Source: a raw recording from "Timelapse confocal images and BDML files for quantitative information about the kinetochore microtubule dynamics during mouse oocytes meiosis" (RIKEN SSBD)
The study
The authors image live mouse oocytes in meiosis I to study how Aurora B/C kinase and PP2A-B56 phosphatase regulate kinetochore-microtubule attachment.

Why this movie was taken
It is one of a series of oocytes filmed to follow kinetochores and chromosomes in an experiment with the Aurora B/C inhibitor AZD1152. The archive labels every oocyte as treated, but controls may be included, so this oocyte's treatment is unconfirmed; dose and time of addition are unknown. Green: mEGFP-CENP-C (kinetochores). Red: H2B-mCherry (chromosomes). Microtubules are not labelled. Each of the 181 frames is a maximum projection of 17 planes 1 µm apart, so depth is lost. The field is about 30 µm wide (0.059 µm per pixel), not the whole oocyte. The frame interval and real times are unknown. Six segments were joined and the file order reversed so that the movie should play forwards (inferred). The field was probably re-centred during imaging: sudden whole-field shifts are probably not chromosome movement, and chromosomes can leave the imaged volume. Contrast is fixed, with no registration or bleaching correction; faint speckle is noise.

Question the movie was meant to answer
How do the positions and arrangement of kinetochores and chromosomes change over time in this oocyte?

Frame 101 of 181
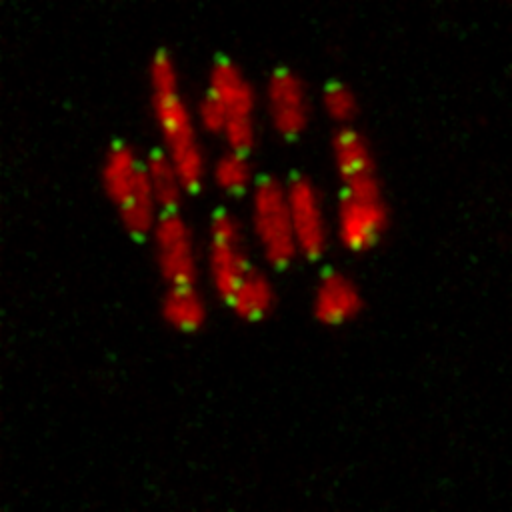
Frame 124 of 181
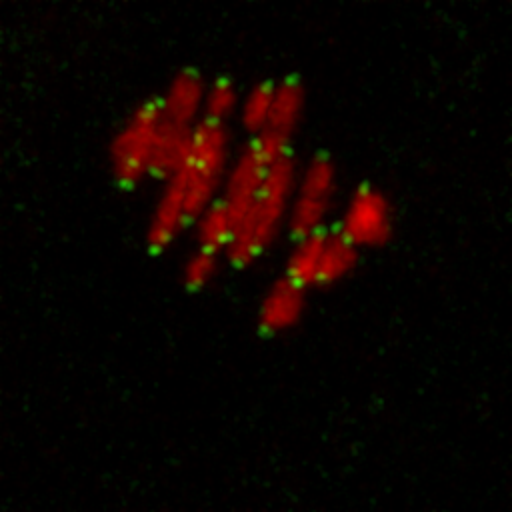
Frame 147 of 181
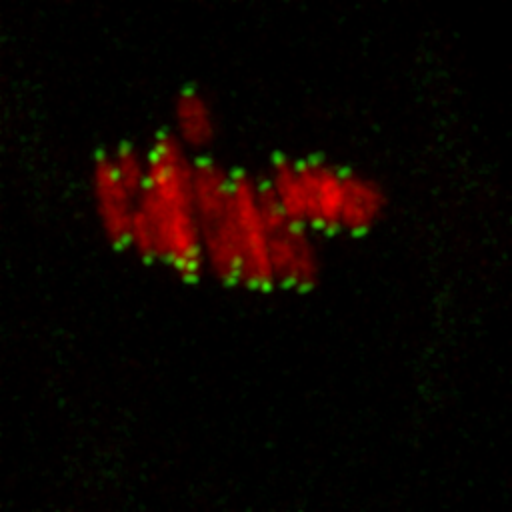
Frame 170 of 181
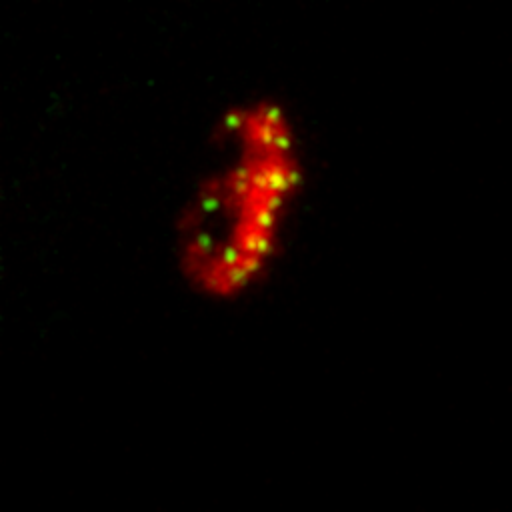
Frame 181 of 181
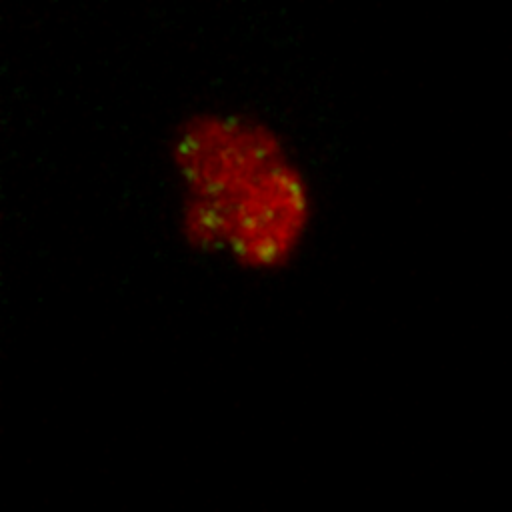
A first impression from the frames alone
Two small chromosomes leave in one interval, in opposite directions, before the rest. Seen: at frame 155 two small chromosomes lie on opposite sides of the plate, kinetochores leading and about 27 µm apart, while the other homologues remain joined. The line between them runs roughly along the spindle axis, and its midpoint falls near the plate's centre. Inference: simultaneous, symmetric release suits one pair whose last link was cut as separase activity began to rise, so it could act as an early sensor of cohesin cleavage. A global drop in polar ejection could also release two independent univalents at once. Either explanation concerns an event before general anaphase.

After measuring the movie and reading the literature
Two chromosomes leave before the others
In one of four filmed mouse egg cells, two similar chromosomes move to opposite sides about two frames before the rest; they may be one loosely joined pair that came apart slightly early, but this could not be traced in depth.

Two tests that would settle the claim could not be run: following both chromosomes back to a shared origin in depth, and a marker of cohesin cutting. What follows is one event in 1 of 4 oocytes; 0 of the other 3 show it on both faces.

In meiosis I the homologous chromosomes of each pair are held together until cohesin on their arms is cut, and the pairs then normally part almost together. Here, at frames 154 and 155, two isolated chromosomes lie on opposite sides of a plate that is still one mass, kinetochores leading. The kinetochores are 13.9, 22.1 and 27.5 um apart at 153, 154 and 155, against at most 6-8 um for isolated intact pairs. General separation begins at 156. Signal and background run smoothly through 153-155, and a projection can only shorten the distances, so the early departure itself is not an artefact of projection. The apparent shared line and the gap behind A, however, could be: depth is lost.

Are they one pair? Probably, not certainly. They leave at the same time in opposite directions with similar chromatin signal. Against this, on the axis measured from the plate they are 1.1-2.9 um out of line; they line up closely only on an axis taken from their own direction. Even then, 2 of 14 kinetochores on the lower face match A's line as well. Similar signal is not unique either, since three other bodies also match one another. B cannot be followed before 152-153.

Two parts of the first reading need correcting. The chromosomes are not the smallest. And the event was not obviously sudden: A stands apart from the plate at 147 with unchanged area and signal. That suggests an overstretched or split pair but does not prove it, because another pair showed such a gap at 107-117 and stayed. A second early pair at 156 is possible only.

In the other movies, L1 shows chromosomes leading on one face by about a frame, L6 shows none, and L9 is too disorganised to judge.

The source paper was not found. The nearest paper opened, Sakakibara 2015, describes pairs stretching beyond 12 um and separating before anaphase, mainly in aged oocytes, then oscillating and often splitting sisters; it did not exclude leaking separase. What is left as new is a direct move to opposite sides with sisters apparently together. Separase normally acts only in the last 30 minutes before polar body extrusion, but the frame interval is unknown, so the lead cannot be placed in that window. Cause, treatment and age remain untested.

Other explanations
Two univalents, or halves of two different bivalents, leaving together (about 0.25). For: lateral mismatch on the independent axis, no 3D origin, B untracked earlier. Against: simultaneous, opposite, similar signal.
Global drop in polar ejection force releasing univalents (about 0.05). For: simultaneous two-sided departure. Against: the rest of the plate stayed one mass at 154-155; no microtubule or ejection marker, so not tested.
Splice, drift or projection artefact making the early departure (about 0.03). Against: the bodies persist over 154-156 with steady signal, no background step at 153-155.
Within the one-pair reading, mechanical premature separation versus early cohesin cleavage: undecided. Mechanical: A apart from 147; but no independent oscillation between poles seen. Cleavage: departure just before anaphase; but no reporter.
AZD1152 effect: not testable, because treatment is unconfirmed.

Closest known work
Nearest: PMC4507009 (opened, passages and a long section), Sakakibara 2015, similar imaging (CENP-C and H2B, 17 planes, 30.4 um field, 3-min interval). Same: bivalents hyperstretch (>12 um), lose visible H2B between homologues and separate before anaphase; a separase leak is not excluded. Differs: those univalents oscillate between poles and their sisters are biased towards splitting; no univalents were seen in young oocytes in its fixed sample and 0/167 young oocytes had errors. What is left as new here: in one oocyte, two bodies go straight to opposite sides just before anaphase with sisters apparently together. I did not find that described in the parts read.
PMC4755749 (opened passages): fixed human oocytes with gapped bivalents and precocious dissociation.
PMC12457643 (opened passages): cites Takenouchi 2024 that the inner plate has more premature separation in aged oocytes; A and B lie near the centre in projection, but depth is unknown. That paper was not found.
PMC12618256 (opened passages): REC8 degradation and premature chromatid separation.
PMC12017502 (opened passages): separase cleavage activity restricted to the final 30 min before polar body extrusion, even with securin depleted. PMC9656630 (opened passages): Rec8 cleavage depends on Aurora B/C. Neither passage describes one pair leading.

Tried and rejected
Splice or drift as the cause: unlikely; the positions of the file joins are not recorded, and 30-frame segments are assumed. 'Smallest chromosomes leave first': not supported for A and B. The gap behind A as proof of early separation: not accepted. My earlier claim that A and B share a line within 0.5 um: withdrawn, because the axis used was the A-B line itself; the plate axis gives 1.1-2.9 um. My earlier claim that a second pair was measured at matching positions at 155: withdrawn, judged by eye only. Full 40-kinetochore count: not achieved (35-39 detected at 152-156), so nondisjunction and pre-existing univalents cannot be excluded by counting. Tracking B before 152: not possible inside the plate.

